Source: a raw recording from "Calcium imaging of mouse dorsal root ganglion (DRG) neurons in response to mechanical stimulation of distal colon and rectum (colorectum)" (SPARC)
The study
The authors remove mouse colorectum with its spinal nerves and dorsal root ganglia (DRGs, T12 to S1) still attached, stimulate the colorectum mechanically and then chemically, and image sensory neurons to learn which respond and in which ganglia they lie.

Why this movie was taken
It is one of many recordings made across ganglia, mice and stimuli; nobody chose it for what it shows. It films the L5 DRG of a female mouse, 19.5 weeks, zymosan group (treatment details not given). VGLUT2 sensory neurons express GCaMP6f, brighter when calcium rises. The file name suggests graded colorectal distension (15 to 60 mmHg); onset times are not recorded. Widefield, live ex vivo. Top: fluorescence as deposited, reduced in size. Bottom: the same field, aligned, showing each spot's rise over its baseline relative to its surroundings (white 4%), lightly smoothed; it hides field-wide changes, and movement, focus shifts or debris can light it up. Rings or crescents are probably dust. 175 frames, one in 12 kept, over about 35 s (timed from this mouse's other recordings), so brief events can be missed. Scale not recorded. Only a small share of the neurons serve the colon.

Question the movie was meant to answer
Do any neurons in this ganglion change their calcium signal during the recording, and if so where, when and for how long?

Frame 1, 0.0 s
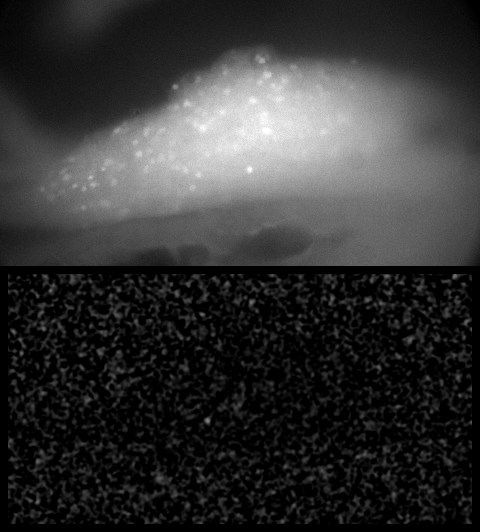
The L5 ganglion holds the cell bodies of sensory neurons, each normally sending one axon branch to the periphery and another to the spinal cord. Most L5 afferents serve the hindlimb. Colorectal afferents are rare here: related imaging placed only 7 of 791 lumbosacral ones in L5, all responding only to higher pressures (PMC6513768). When the colorectum is stretched, mechanically gated channels in its afferent endings depolarise them and spikes travel to the ganglion. Spikes that invade the soma open voltage-gated calcium channels, and GCaMP6f brightens, then returns to baseline within about one to two seconds in these somata (PMC6513768). Distension, probably graded here, tests which somata do this; zymosan can sensitise such afferents, though one recording cannot show that.

The ganglion now looks largely quiet. Dozens of somata stand out, densest toward one tapering end and along the upper margin, over a diffuse glow from deeper, out-of-focus tissue. Their brightness reflects resting calcium, indicator level and depth, so a bright cell is not necessarily firing. The change map is mostly noise, except for one weak, compact spot within the ganglion, about soma-sized. It may be a neuron slightly above its baseline, but later frames must show whether it rises, falls or was noise.

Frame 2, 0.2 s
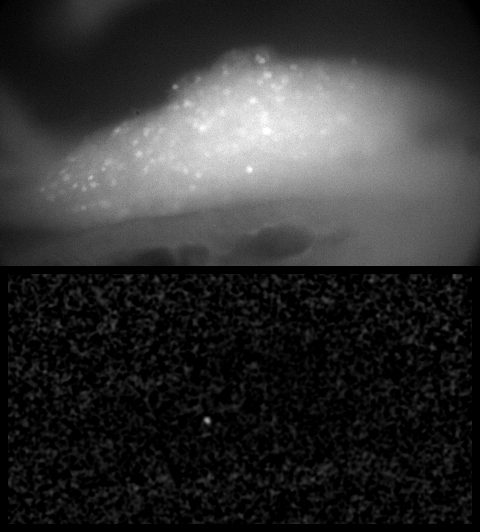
One neuron probably holds raised calcium while the rest of the ganglion stays quiet. The compact spot from the first frame persists at the same place and stands out more clearly, while the speckle around it has changed. That makes random noise less likely, although smoothing means that neighbouring frames are not fully independent. The spot coincides with a dim soma in the mid-ganglion, and the rise is only a few percent, so its resting glow barely changes in the raw view.

The signal was already up when the kept frames began, so its onset was missed. Low-rate firing, with each spike adding calcium before the last is cleared, could sustain such a level, as could a slow drift down from earlier activity. Nothing yet ties it to distension; ongoing spontaneous firing would look the same. The many brighter somata show no matching change, which argues against movement or a focus shift and fits a single-cell event.

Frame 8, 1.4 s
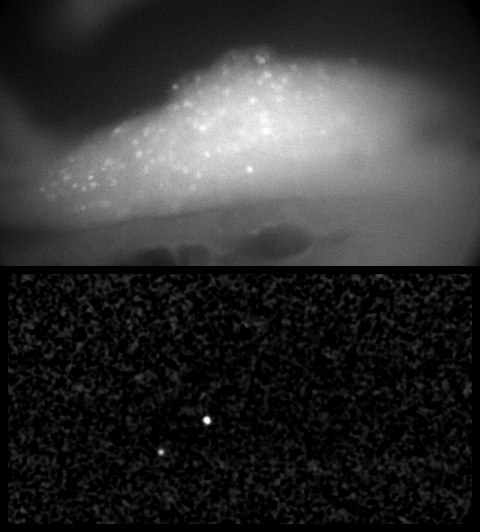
Two neurons have loaded calcium, one shortly after the other. The mid-ganglion cell climbed until it passed the map's 4% ceiling, and its soma, barely visible before, now stands out in the raw view at about 7% above baseline. That corrects my earlier alternative of a slow decline: the first frames caught the cell early in its rise. A second, weaker spot emerged at about 0.4 to 0.6 s, nearer the tapering end and the lower margin; its soma reached about 3.5% by 1.0 s and is now levelling off.

GCaMP6f responds to a single spike within tens of milliseconds, so climbs lasting about a second suggest trains of spikes whose calcium adds up faster than it is cleared. The staggered starts could reflect two afferents with different thresholds sharing one growing stimulus, such as distension, or unrelated spontaneous firing. Neighbouring somata stay flat, so neither rise looks like movement, and the space between the two argues against calcium simply spreading from cell to cell.

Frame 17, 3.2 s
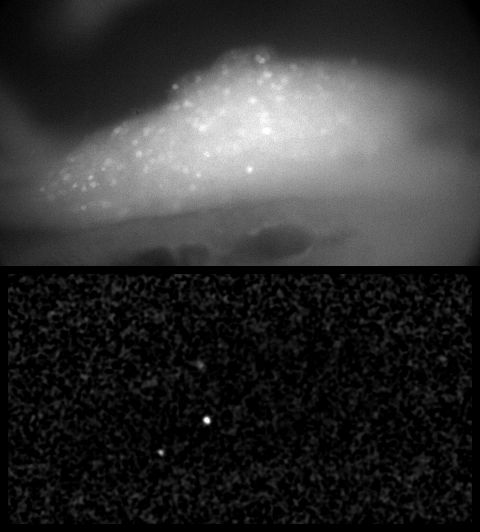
The mid-ganglion neuron's calcium has just dipped and is rising again, the second neuron holds a plateau, and a third cell has probably joined them. The mid-ganglion soma fell from about 7% above baseline at 2.2 s to about 4.5% at 3.0 s, then rebounded to over 6% by 3.2 s. The map's ceiling hides most of this, showing only a slightly narrower saturated core. A short pause in spiking, followed by a new train, would explain it. The second cell stopped climbing by about 1.0 to 1.4 s and stays at a few percent. About two seconds without decline outlasts one brief burst, so continued firing, with calcium entry roughly balancing clearance, is the likelier explanation.

The third signal appeared abruptly at about 2.0 s, between the mid-ganglion cell and the upper margin, and holds near 2%. It recurs in the same place, unlike the speckle, but its blurred outline suggests a deeper, out-of-focus soma. Staggered recruitment would suit a growing distension reaching higher-threshold afferents, but independent spontaneous firing remains possible. Most other somata stay flat.

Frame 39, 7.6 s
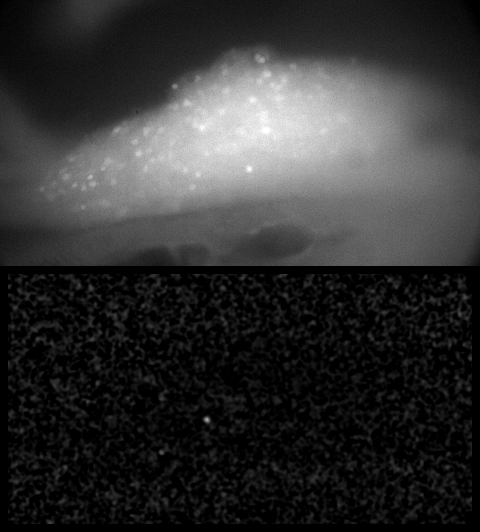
The three neurons are now unloading calcium, after the mid-ganglion cell passed through a second, higher crest. Its soma reached 8 to 9% above baseline around 4.0 to 5.2 s, so my picture of a pause followed by a new spike train holds. It then declined slowly, hidden above the map's ceiling, and steeply after 6.6 s, from about 6.4% to 3% by 7.6 s. The second cell weakened stepwise from about 4.0 s, lingered at 1 to 2% until 5.4 s and returned to baseline by about 6.4 s; a faint signal since 7.0 s could be a little renewed firing. The third fell to about half by 5 s and keeps only a trace.

The mid-ganglion cell's slow decline suggests firing that gradually slackened. Halving within the last second is close to the pace at which pumps and exchangers clear calcium once spikes become sparse. First on and last off would suit a low-threshold afferent during a falling or adapting stimulus, but small signals also vanish into noise sooner, and independent spontaneous bouts remain possible.

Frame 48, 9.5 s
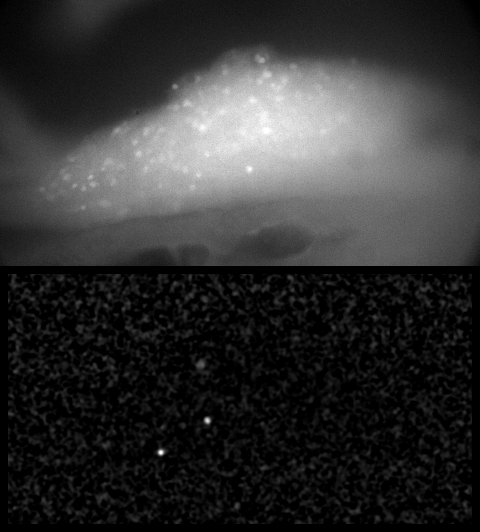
The ganglion has begun a second bout of activity, with the cells firing in a different order. The second cell, near the lower margin, rose sharply between 7.6 and 8.0 s and is now near or at the map's ceiling, above its first plateau, so the faint signal up to 7.6 s was probably the start of this rise. The mid-ganglion cell kept clearing calcium to little more than 1% by about 8.6 s, then rebounded by 9.3 s, probably as a new spike train began. The third, blurred signal returned with it and is strengthening. A fourth neuron, beside the second cell toward the upper margin, rose from about 8.0 s to some 2% at 8.6 s and had largely cleared by 9.3 s. Its signal sits on a visible resting soma, and the same soma fires in other recordings of this ganglion, so it is a real cell giving a short spike train.

The second cell climbed while the mid-ganglion cell fell, which weakens my idea of fixed thresholds reading one shared stimulus. Separate receptive fields, different adaptation or independent spontaneous bursting fit better; a new distension step remains possible but unproven.

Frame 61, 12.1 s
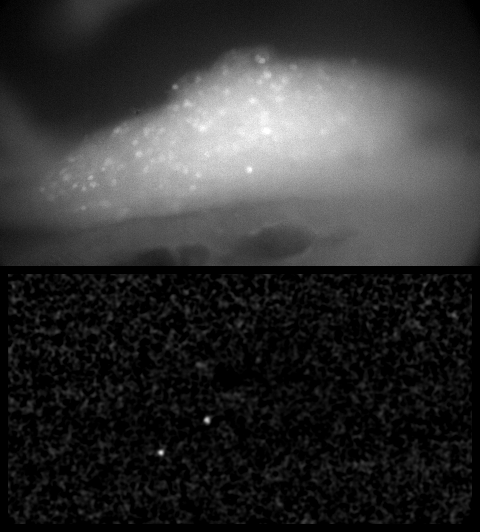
The second bout has become a shared plateau, and its drive may now be easing. The mid-ganglion neuron kept loading calcium until about 10.3 s, held near or above the map's ceiling through 11.7 s, then fell to roughly 3% by 12.1 s. The second neuron stayed near the ceiling for most of the interval and weakened only slightly at the end. Its rise has now lasted over four seconds, so repeated spiking is far likelier than slow clearance after one burst.

The third, blurred signal peaked between about 10.3 and 10.9 s and has since weakened but not vanished. The fourth neuron's small residue faded by about 10.9 s, and it has not fired again.

The overlap leaves room for shared drive, although the cells' different time courses still favour partly separate inputs or spontaneous bursting. The mid-ganglion cell's drop probably means slower firing, but it rests on few frames, in which patchy background changes suggest slight movement or defocus.

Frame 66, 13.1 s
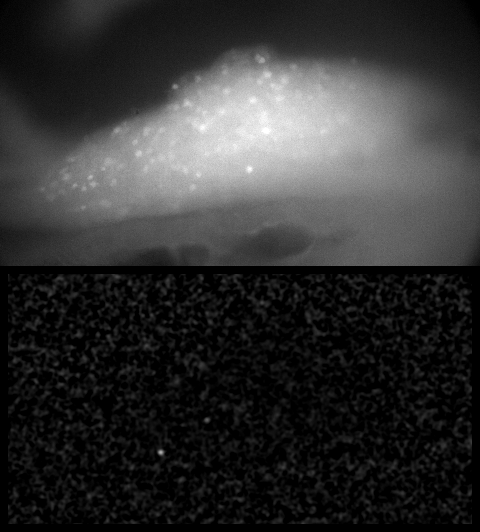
The mid-ganglion neuron is clearing the calcium from its second bout, while the second neuron, near the lower margin, is still loaded. The mid-ganglion signal falls from about 3% to between 1 and 2% over this second. It keeps falling after the patchy background change fades at about 12.7 s, so the drop I treated cautiously at 12.1 s now looks like a real slowing of firing. Pumps and exchangers are probably removing calcium faster than the remaining spikes, if any, admit it. The third, blurred signal also declines, to about half its peak, and stays faintly visible.

The second neuron weakens only slightly and stays near 3%, which probably requires continued spiking. In the first bout it faded well before the mid-ganglion cell; now it outlasts it. That reversal counts against my earlier reading of the mid-ganglion cell as simply the lower-threshold afferent, and favours separate inputs, different adaptation or spontaneous bursting. No new neuron has clearly joined.

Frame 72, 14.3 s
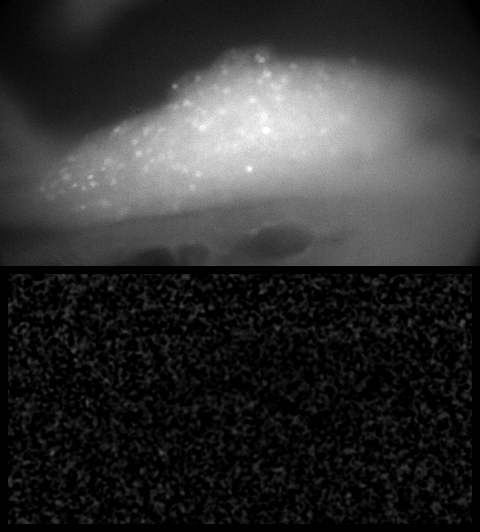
The ganglion has returned to quiet, with every neuron that took part in the second bout now back near its baseline. The mid-ganglion neuron cleared its last visible calcium first, sinking into the noise by about 13.5 s. The second neuron, near the lower margin, followed: it fell from about 3% at 13.1 s through a weak spot at 13.9 s to a trace barely above the speckle now. The third, blurred signal completed its slower fade over the same second.

The second neuron's smooth fall over roughly a second is close to the pace expected when GCaMP6f follows calcium removal after spiking stops or becomes sparse. Its raised signal lasted over six seconds, so firing was probably sustained and then ended fairly quickly. All three cells ending within about a second of each other would suit a stimulus being withdrawn, but adaptation or spontaneous bursts ending separately remain possible. Sparse firing could also continue below detection. No new neuron stands out reliably.

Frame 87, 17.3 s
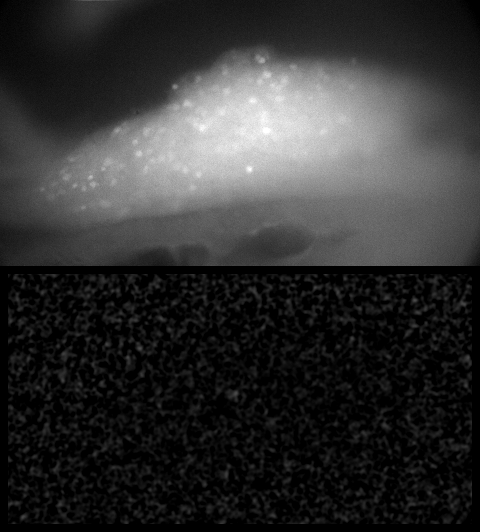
The ganglion stays quiet for about three seconds, its longest shared lull so far. The mid-ganglion neuron stays at baseline, and the second neuron, near the lower margin, sheds only a last trace of residual calcium within the speckle. Neither the third signal nor the fourth neuron fires again, and the many bright somata keep a steady resting glow. The afferents are therefore probably silent or firing too sparsely for GCaMP6f to show in this view.

A faint patch slightly above the speckle appears at 17.3 s in the mid-ganglion, but well away from the first neuron, nearer the upper margin and the broad end. The first neuron's own soma is flat, so the patch does not mark its return. It is barely stronger than the noise and does not count as an event.

A shared pause would suit removal of a stimulus, but it would also fit a gap between spontaneous bursts. Without onset times, the silence cannot separate the two.

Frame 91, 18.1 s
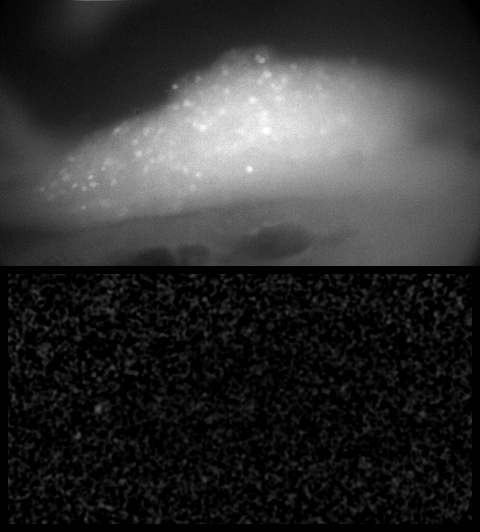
A new neuron may be starting to load calcium at the tapering end of the ganglion, close to its upper margin, while the cells from the two earlier bouts stay near baseline. A compact, soma-sized spot appears there by 17.7 s, persists at 17.9 s and is slightly brighter now, at roughly 1% on the map. A weaker spot deeper in the same dense cluster of somata is faint at 17.9 s and clearer now. Sparse spiking could explain such small, slow rises, but both are barely above the speckle. Because the stronger one lies near the tissue edge, slight movement could also produce it.

The mid-ganglion patch seen at 17.3 s lingers as a diffuse, slightly shifting smear, then sinks back. It does not sit on the soma of any earlier active neuron, so it was probably noise or an optical blemish as the tissue shifted. If the new spots grow, other afferents are being activated while the earlier ones rest, which would again favour separate inputs or spontaneous firing.

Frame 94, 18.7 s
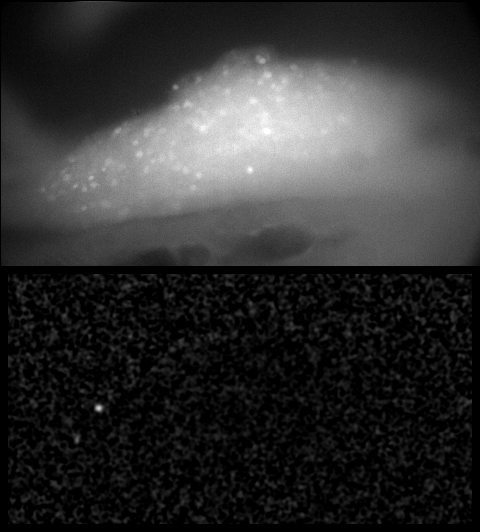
A fresh afferent is now loading calcium at the tapering end, close to the upper margin. Its soma-sized spot strengthens in every kept frame, from roughly 1% on the map at 18.1 s to about 3% or more now. A climb lasting around a second, like those of the first two neurons, suggests repeated spikes whose calcium adds up faster than pumps clear it. The ganglion shifts slightly as the signal grows, and the spot sits at the tissue edge, but the rest of that edge stays dark, so movement is a less likely cause. The same soma gives a similarly brief rise in another recording of this ganglion, taken during shear flow, which supports a real neuron.

The weaker spot, deeper in the same cluster, looks fainter at 18.3 s, but its local signal stays about 1% above baseline and reaches about 2% now, even after allowing for the shift. It is probably a second neuron loading more slowly, though it lies among bright somata and is still weak.

The neurons from the first two bouts stay near baseline. These tapering-end cells therefore do not follow the earlier cells' drive: they have different receptive fields, higher thresholds or spontaneous firing.

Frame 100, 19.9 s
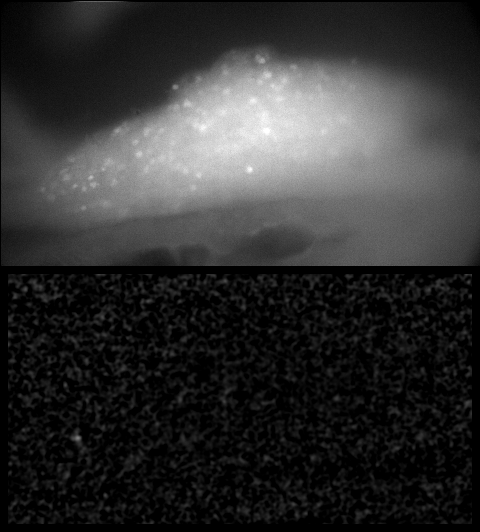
The afferent at the tapering end, beside the upper margin, has finished a short bout of firing, while the second cell deeper in the same cluster goes on loading calcium. The first cell peaks at about 18.9 s, near the map's ceiling, then falls and is lost in the speckle by 19.9 s. It climbed and cleared within a little over two seconds, with no plateau, which suggests one brief spike train followed by calcium removal. The two earlier neurons held their calcium for several seconds.

The deeper cell stays between about 1 and 2% from 18.9 to 19.7 s, dipping into the map's speckle near 19.5 s, then strengthens to a compact spot now. Its persistence at the same place makes it a more credible neuron than I allowed at 18.1 s. The two bouts overlap, since the deeper cell was already weakly raised as its neighbour climbed, but it keeps rising while the neighbour falls. One shared movement is therefore unlikely to explain both, and their firing differs in timing even if some drive is shared. The neurons of the first two bouts stay near baseline.

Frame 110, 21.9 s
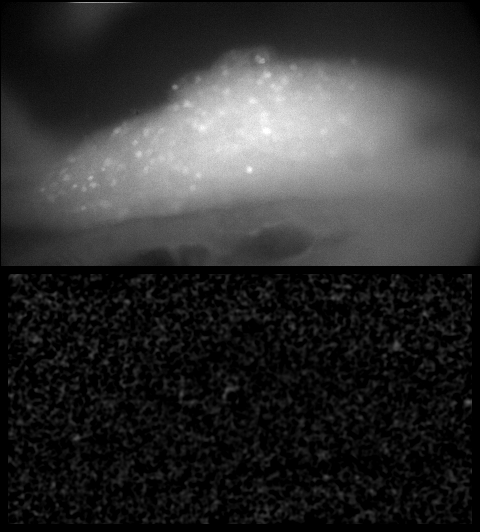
The second afferent at the tapering end, deeper in the cluster, passes the peak of its bout. Its calcium builds to roughly 3 to 4% by about 20.5 s, holds near that level until about 21.3 s, then falls and is almost back in the speckle at 21.9 s. It stays compact and in one place over many kept frames while neighbouring bright somata stay flat, so I now accept it as a neuron. A few sparse spikes, then a denser train of a second or so, followed by pumps and exchangers clearing calcium, would explain the weak early signal, the later peak and the fall.

Its upper-margin neighbour stays quiet throughout, so the two cells peak in succession although their bouts overlapped. That favours partly separate drives; different thresholds to one stimulus remain possible. The earlier neurons show no convincing return. A faint crescent in the mid-ganglion is more likely dust or slight movement than a soma, and a weak spot toward the broad end appears only at 21.9 s, too briefly to count.

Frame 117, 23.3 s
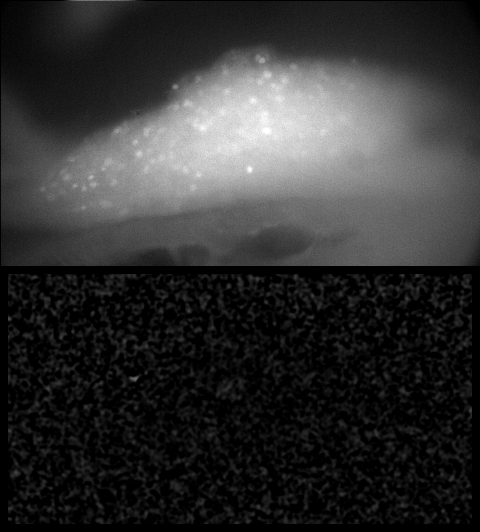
The ganglion settles back into quiet, as the second afferent at the tapering end finishes its bout. It keeps a weak signal through about 22.3 s and sinks into the speckle by 23.1 s. That tail of about a second fits GCaMP6f following the removal of residual calcium by pumps and exchangers, perhaps prolonged by a few sparse spikes.

A small wedge-shaped spot appears abruptly at 23.3 s on the upper margin, between the tapering end and the mid-ganglion. It lies beside a dark speck just as the preparation shifts slightly, so movement at the edge is likelier than a neuron firing, unless later frames show it persisting.

The mid-ganglion crescent fades by about 22.5 s and the broad-end spot does not last, so neither counts as activity. A diffuse mid-ganglion patch at 23.3 s is too weak to count as renewed firing, and the neurons of the first two bouts remain near baseline.

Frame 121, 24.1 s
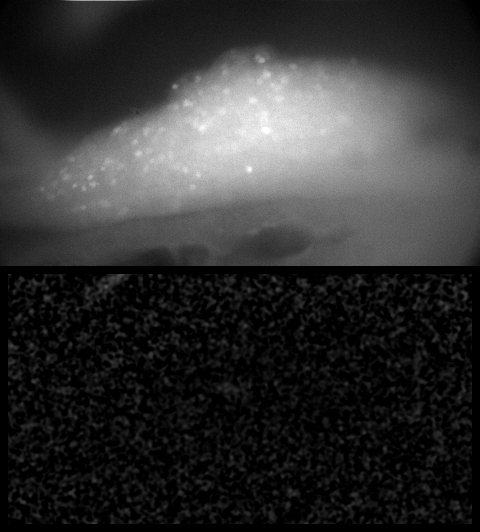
The ganglion is mostly quiet for this 0.8 s, but the mid-ganglion neuron probably gives one small, brief calcium rise. Its soma reaches about 2% above baseline at 23.5 s, as a faint compact spot, and falls away within roughly half a second. One or a few spikes could produce it. The preparation shifts slightly at the same moment, but neighbouring somata show no comparable rise, so it is a plausible though unconfirmed flicker of activity.

The wedge on the upper margin shrinks at 23.5 s and is gone by 23.7 s, without the growth or smooth decay of the earlier neurons, which supports edge movement over a calcium event. A broad streak that appears from 23.5 s lies outside the ganglion, on the out-of-focus tissue beyond its upper margin, so it probably reflects that tissue shifting.

The diffuse mid-ganglion patch lingers without strengthening. It lies at the site of the earlier crescent and not on the active neuron, so an optical blemish or small drift in focus explains it best. The other afferents remain near baseline, so any firing they continue is too sparse for GCaMP6f to reveal here.

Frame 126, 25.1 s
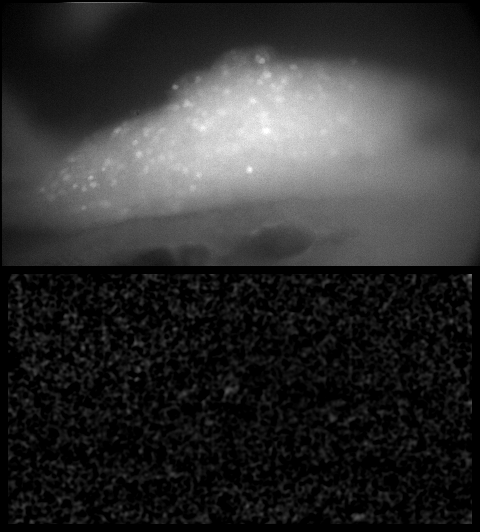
The ganglion stays quiet for another second, and no soma shows a rise that counts as firing. The diffuse mid-ganglion patch sinks into the speckle by about 24.5 to 24.7 s, then returns faintly at 24.9 s and is slightly more compact at 25.1 s, just as the whole preparation shifts a little. It sits where the crescent lay earlier, away from the mid-ganglion neuron, whose own soma is less than 1% above baseline. Dust or a focus change is therefore likelier than calcium in a deep neuron.

The streak beyond the upper margin is mostly gone by 24.5 s, and a small spot at 25.1 s lies below the ganglion, so neither reports neuronal calcium. The afferents at the tapering end and near the lower margin remain at baseline. They are silent or firing too sparsely to detect, and without stimulus times this lull could be either a pause in distension or a gap between spontaneous bursts.

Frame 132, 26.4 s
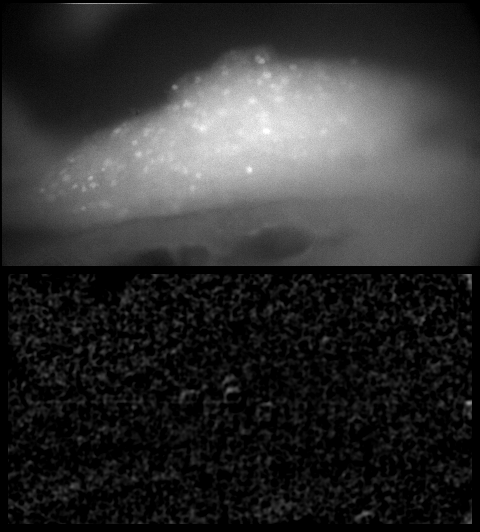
The ganglion shows no sustained calcium rise, but the mid-ganglion neuron probably gives another brief one. A small, compact spot on its soma appears by 25.5 s, is clearest at 25.7 s, at nearly 2% above baseline, and is gone by 26.4 s. One or a few spikes could produce so short a transient, with calcium cleared in about a second. It coincides with a shift of the preparation, which could exaggerate it, but nearby somata and background show nothing as large, and it sits exactly where the first bouts occurred. It resembles the weaker flicker at 23.5 s, so the cell may be firing sparsely through this lull.

The diffuse mid-ganglion patch sharpens into stacked crescents by about 25.5 s, while a similar arc and later a fainter broken ring appear nearby. These arcs hold together at a steady strength instead of filling a soma and then decaying. They most likely come from dust on the optics as the preparation settles in a slightly shifted position. The other afferents of the earlier bouts stay near baseline.

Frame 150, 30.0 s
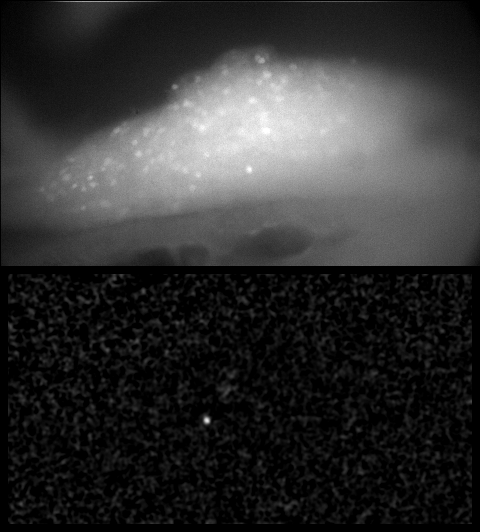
The ganglion stays quiet for about three more seconds, then the first mid-ganglion neuron fires again. Its soma shows nothing above the speckle at 29.4 s, begins to brighten at 29.6 to 29.8 s, and by 30.0 s is a round spot near the map's ceiling that also stands out in the raw view. It lies exactly where the first two bouts and the brief spot at 25.7 s occurred, so this is that cell returning. Calcium rises by about 4% within 0.4 s or so. That is nearly as abrupt as the second neuron's rise at 7.6 to 8.0 s, so a dense train of spikes is likelier than slowly accumulating sparse ones.

The preparation shifts as the spot appears, but its brighter neighbours stay flat, so calcium entry is the better explanation. The arcs largely fade with that shift, supporting dust as their source. Because the cell fires alone after a long lull, spontaneous firing or a private input remains as plausible as distension.

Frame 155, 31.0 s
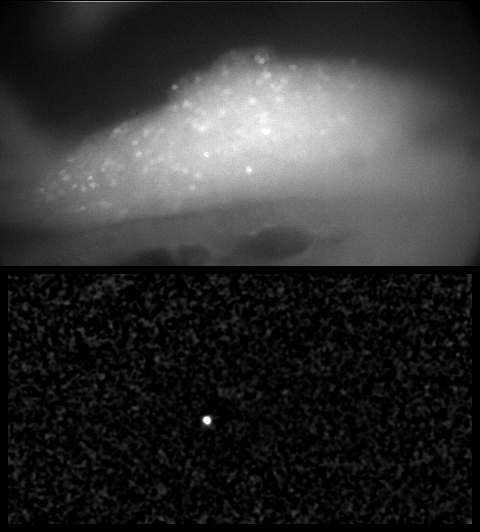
The mid-ganglion neuron goes on loading calcium, so its firing has continued rather than ending as one brief burst. Its soma climbs from about 4% above baseline at 30.0 s to over 8% by 30.6 s and nearly 10% at 31.0 s, its largest signal in the recording, and shows no decline; the map passes its 4% ceiling by about 30.2 s and hides most of this. Much of the light here is out-of-focus glow: the soma's own contrast over its surroundings grows severalfold, so the true change in the cell is far larger than ten percent. After a short burst, GCaMP6f would probably have begun to dim over this time, so calcium entry with continuing spikes is likely outpacing or matching pumps and exchangers.

The remaining dust patch fades without affecting the spot, and even a brighter soma nearby stays flat, making movement still less likely. No other afferent has clearly joined by 31.0 s. For this first second the cell is driven alone, through its own receptive field, a lower threshold or spontaneous firing; distension exciting this afferent first remains possible.

